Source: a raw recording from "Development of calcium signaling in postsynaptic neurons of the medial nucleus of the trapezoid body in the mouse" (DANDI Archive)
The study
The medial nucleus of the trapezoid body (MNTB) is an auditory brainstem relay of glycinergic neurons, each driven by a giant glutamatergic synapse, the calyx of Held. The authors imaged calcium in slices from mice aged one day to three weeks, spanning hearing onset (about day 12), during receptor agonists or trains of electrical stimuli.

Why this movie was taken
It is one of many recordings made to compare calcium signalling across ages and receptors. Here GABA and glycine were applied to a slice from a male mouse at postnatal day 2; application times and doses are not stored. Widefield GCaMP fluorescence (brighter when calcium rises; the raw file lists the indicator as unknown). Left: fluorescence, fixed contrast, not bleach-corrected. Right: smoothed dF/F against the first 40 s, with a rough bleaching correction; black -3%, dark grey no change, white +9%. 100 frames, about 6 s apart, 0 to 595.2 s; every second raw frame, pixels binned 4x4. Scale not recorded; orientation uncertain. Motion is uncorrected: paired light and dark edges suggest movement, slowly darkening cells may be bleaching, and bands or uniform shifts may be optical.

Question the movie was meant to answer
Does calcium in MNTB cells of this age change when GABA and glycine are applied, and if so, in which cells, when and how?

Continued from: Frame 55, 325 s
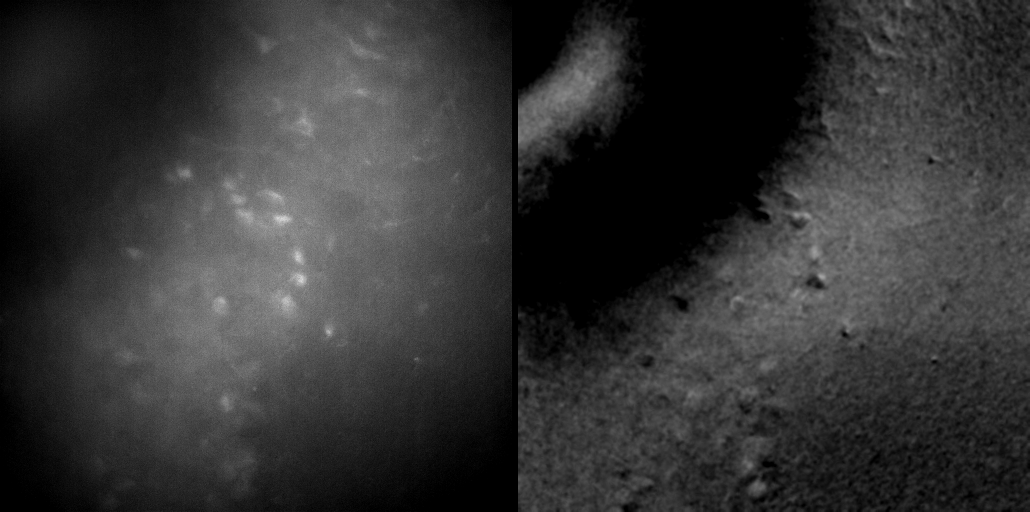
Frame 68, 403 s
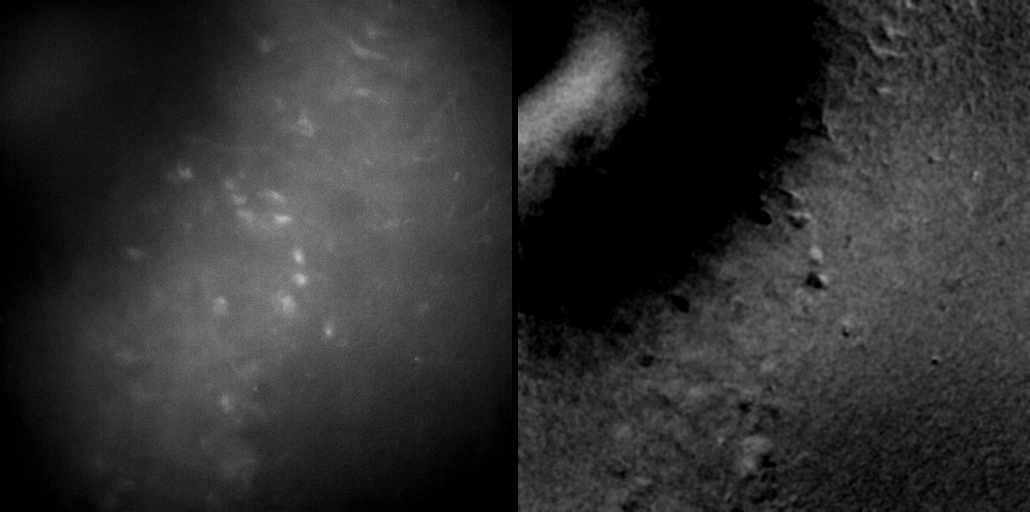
The central MNTB neurons still show no coordinated calcium response, so GABA or glycine, if present, is not driving sustained calcium entry across the population. One cell just below the central group looks increasingly light in the dF/F map by 379–403 s, but its own fluorescence is falling, only more slowly than that of the tissue around it, so it is not filling with calcium. The neighbour directly beneath it keeps a large dark area with a bright side. The tapering upper cells also gain sharper edges, supporting continued movement.

Near the lower end of the tissue, the lower candidate cell loses most of its signal by 331 s and is quiet from 337 s. Its rise therefore lasted about half a minute, much like the earlier lower patch, and calcium clearance by pumps and exchangers could end it on that scale. Its upper neighbour instead keeps a rounded patch that strengthens slowly beside a dark spot, as expected if a cluster of labelled cells there has shifted.

The dark margin barely advances overall, although the upper tissue keeps sliding away from it at much the same pace, so the dark zone does not simply track the slice's drift. The broader brightening comes and goes with the optical bands.

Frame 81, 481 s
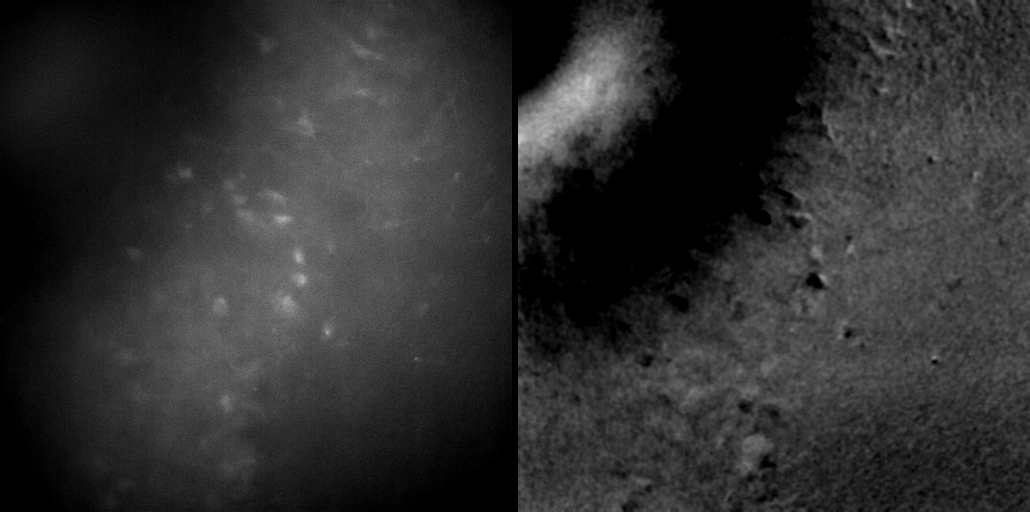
The central MNTB neurons still show no shared calcium rise. The light patch in the cell just below them weakens by 481 s while the neighbour beneath loses much of its bright side and stays dark; both cells keep losing fluorescence along with the tissue around them. A faint small cell beside them gains a bright mark by 481 s, too isolated to indicate recruitment.

Near the lower end of the tissue, the upper candidate keeps its rounded patch throughout, roughly level after its slow growth. Pumps and exchangers would normally clear a brief calcium load within this time, so either calcium entry continues or, more probably, the labelled cluster there has shifted.

A few compact spots near the dark margin remain filled and dark. Inhibition lowering resting calcium could contribute, but their outlines have not blurred and they dim together with their surroundings, so bleaching or shading is more plausible. With the bands off, the dark margin contracts slightly in the dF/F map while the tissue's own fluorescence there still declines, so this is not recovery. The tissue-wide brightening at 445 s is the optical bands again.

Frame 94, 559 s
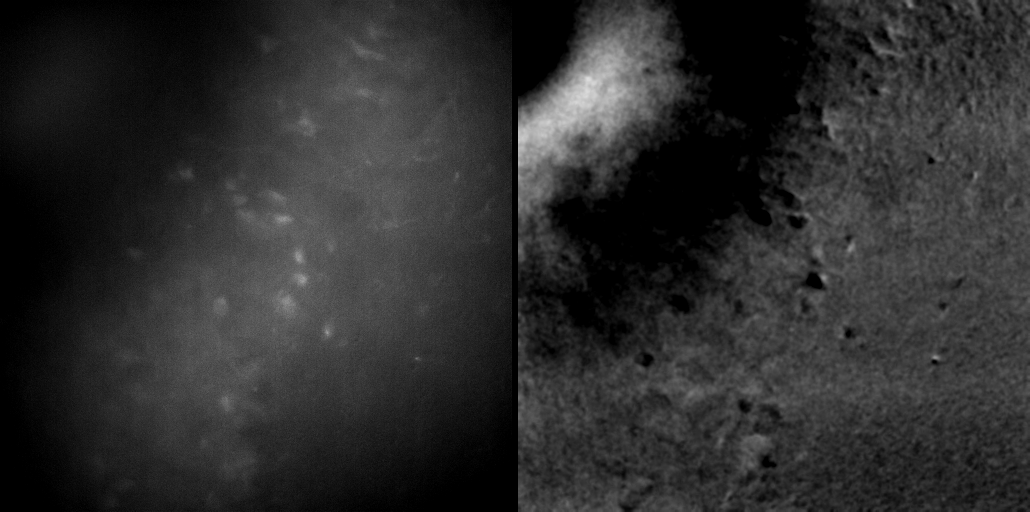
The MNTB cells still show no calcium rise by 559 s, and several now stand out as dark. The upper central somata and a few scattered cells along the margin and toward the lower end of the tissue become more distinct, filled dark spots, and the upper central group also looks dimmer in the fluorescence itself. GABA or glycine could lower resting calcium by holding calcium channels shut, but the dimming is gradual, has no clear shared onset, and takes about the same share of light from several central somata as from the tissue immediately around them. Their outlines have stayed nearly as sharp as at the start. Ordinary bleaching, which leaves bright cells looking darker than a region-wide correction allows for, is therefore more likely than focus loss or a response confined to these cells.

The dark margin seems to retreat: with the edge bands off at both ends of the interval, its lower part is lighter and the bright corner arc is broader. The tissue there has not regained light, however. Its fluorescence is still falling, and it only appears to recover because the bleaching correction is tied to the end of the recording. The upper tissue also keeps sliding the same way, so the slice has not settled back. The upper candidate keeps its patch and adjoining dark spot, favouring displacement over continuing calcium entry. The tissue-wide brightening from 505 s, fading by 559 s, follows the bands.

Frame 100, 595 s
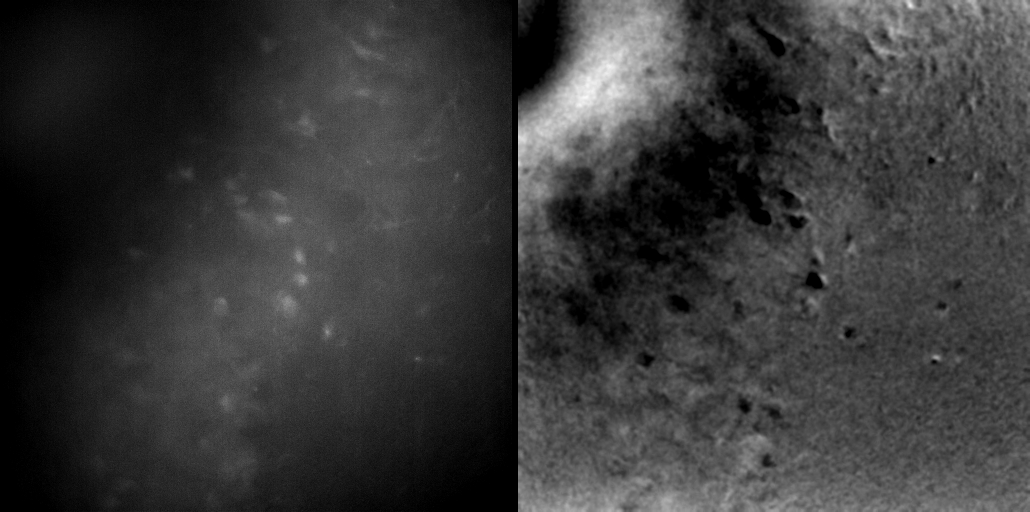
The MNTB neurons end the recording without a convincing calcium response. The central somata stay dark through 595 s with almost unchanged shapes, and none brightens or recovers, so this looks more like accumulated bleaching than reversible inhibition. Near the upper margin, elongated, cell-sized dark spots emerge as the saturated dark zone lightens; these labelled cells dimmed earlier, hidden within it, and are now at roughly a quarter of their starting contrast. Much of the lightening is abrupt at 571 s, when the optical bands return. The further paling between 577 and 595 s is no recovery, because the margin's own fluorescence does not rise and the map's correction simply meets the signal at the end of the recording.

The rounded patch near the lower end persists beside its dark spot, weaker than at its height.

GABA or glycine therefore produced no detectable sustained calcium rise across these cells. Chloride conductance may have shunted them without opening calcium channels, but poor drug delivery, unresponsive cells or missed brief transients remain possible, because drug timing is unknown and no stimulus visibly proves the cells can respond.

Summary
In newborn auditory brainstem, as known from other work, neurons often hold enough chloride for GABA and glycine to depolarise them; in the MNTB the switch to hyperpolarisation comes only at about day 12 (PMC10709408). If depolarisation opens voltage-gated calcium channels, GCaMP should brighten throughout each soma; if the open chloride channels mainly shunt the membrane, calcium may stay flat or fall. Here the labelled cells were quiet at 0 s and showed no sustained shared rise through 595 s. From 48 s, cells far apart gained paired light and dark edges as the slice shifted. At 144–168 s many somata and the surrounding tissue brightened briefly together, but while the slice was lurching. Near the lower end of the tissue, two round, soma-sized patches brightened for about half a minute each, at 192–222 s and 301–325 s, in different places; a third patch grew slowly beside a dark spot and fits displacement. A dark zone spread inward along the tissue margin, most strongly by 301–325 s. Its later paling is not recovery, because fluorescence there kept falling. By 559–595 s several somata were filled dark spots, most simply explained by bleaching.

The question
The movie answers this only partly. It shows no sustained, population-wide calcium rise: most central somata carry edges without filling at 120, 228 and 325 s, and are mostly dark at 595 s. The one shared change, at 144–168 s, raised several somata by about 10–25% in contrast, but a few cells dimmed, cell-poor tissue brightened too and the slice moved, so it cannot be called calcium. The two lower patches are the best candidate calcium increases, since they fill, have no dark partner and do not follow the bands. They involve only two possible cells, and drifting material could mimic them. Lurches near 120 and 294–300 s recur in several other recordings of the series and may mark solution switches, but application times are not stored, so no change can be given a latency. The late dimming cannot be assigned to inhibition. Six-second sampling could miss brief transients, and no positive control shows that these cells could respond. The result is therefore not evidence that the receptors are absent or inactive.

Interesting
First, the shared brightening at 144–168 s, some 25 s after the lurch at 120 s, could be a small depolarising response hidden in movement. Confidence is low. Faster imaging with a calcium-insensitive reference, with logged drug times and with and without gabazine plus strychnine, would test this.

Second, the two lower patches could be cells that still depolarise, or spontaneous calcium entry. That two local events of similar length happened is fairly certain; their cellular origin is not. Repeating the application while focusing on that depth, then adding a calcium-channel blocker, would separate these.

Third, cells along the margin fell to about a quarter of their starting contrast while many central ones kept half or more, yet stayed sharp. Shading by the out-of-focus object drifting in from the corner, stronger bleaching or a real fall in calcium could do this; focus loss is unlikely. Drug-free recordings under identical light, then washout, would help.

Fourth, some labelled cells have tapering or branched processes, while others are compact. They could include other neurons or glia, which would handle chloride differently and blur a population answer. Post-recording staining for neuronal, glial and MNTB markers, with gramicidin-perforated recordings of chloride reversal, would test this.

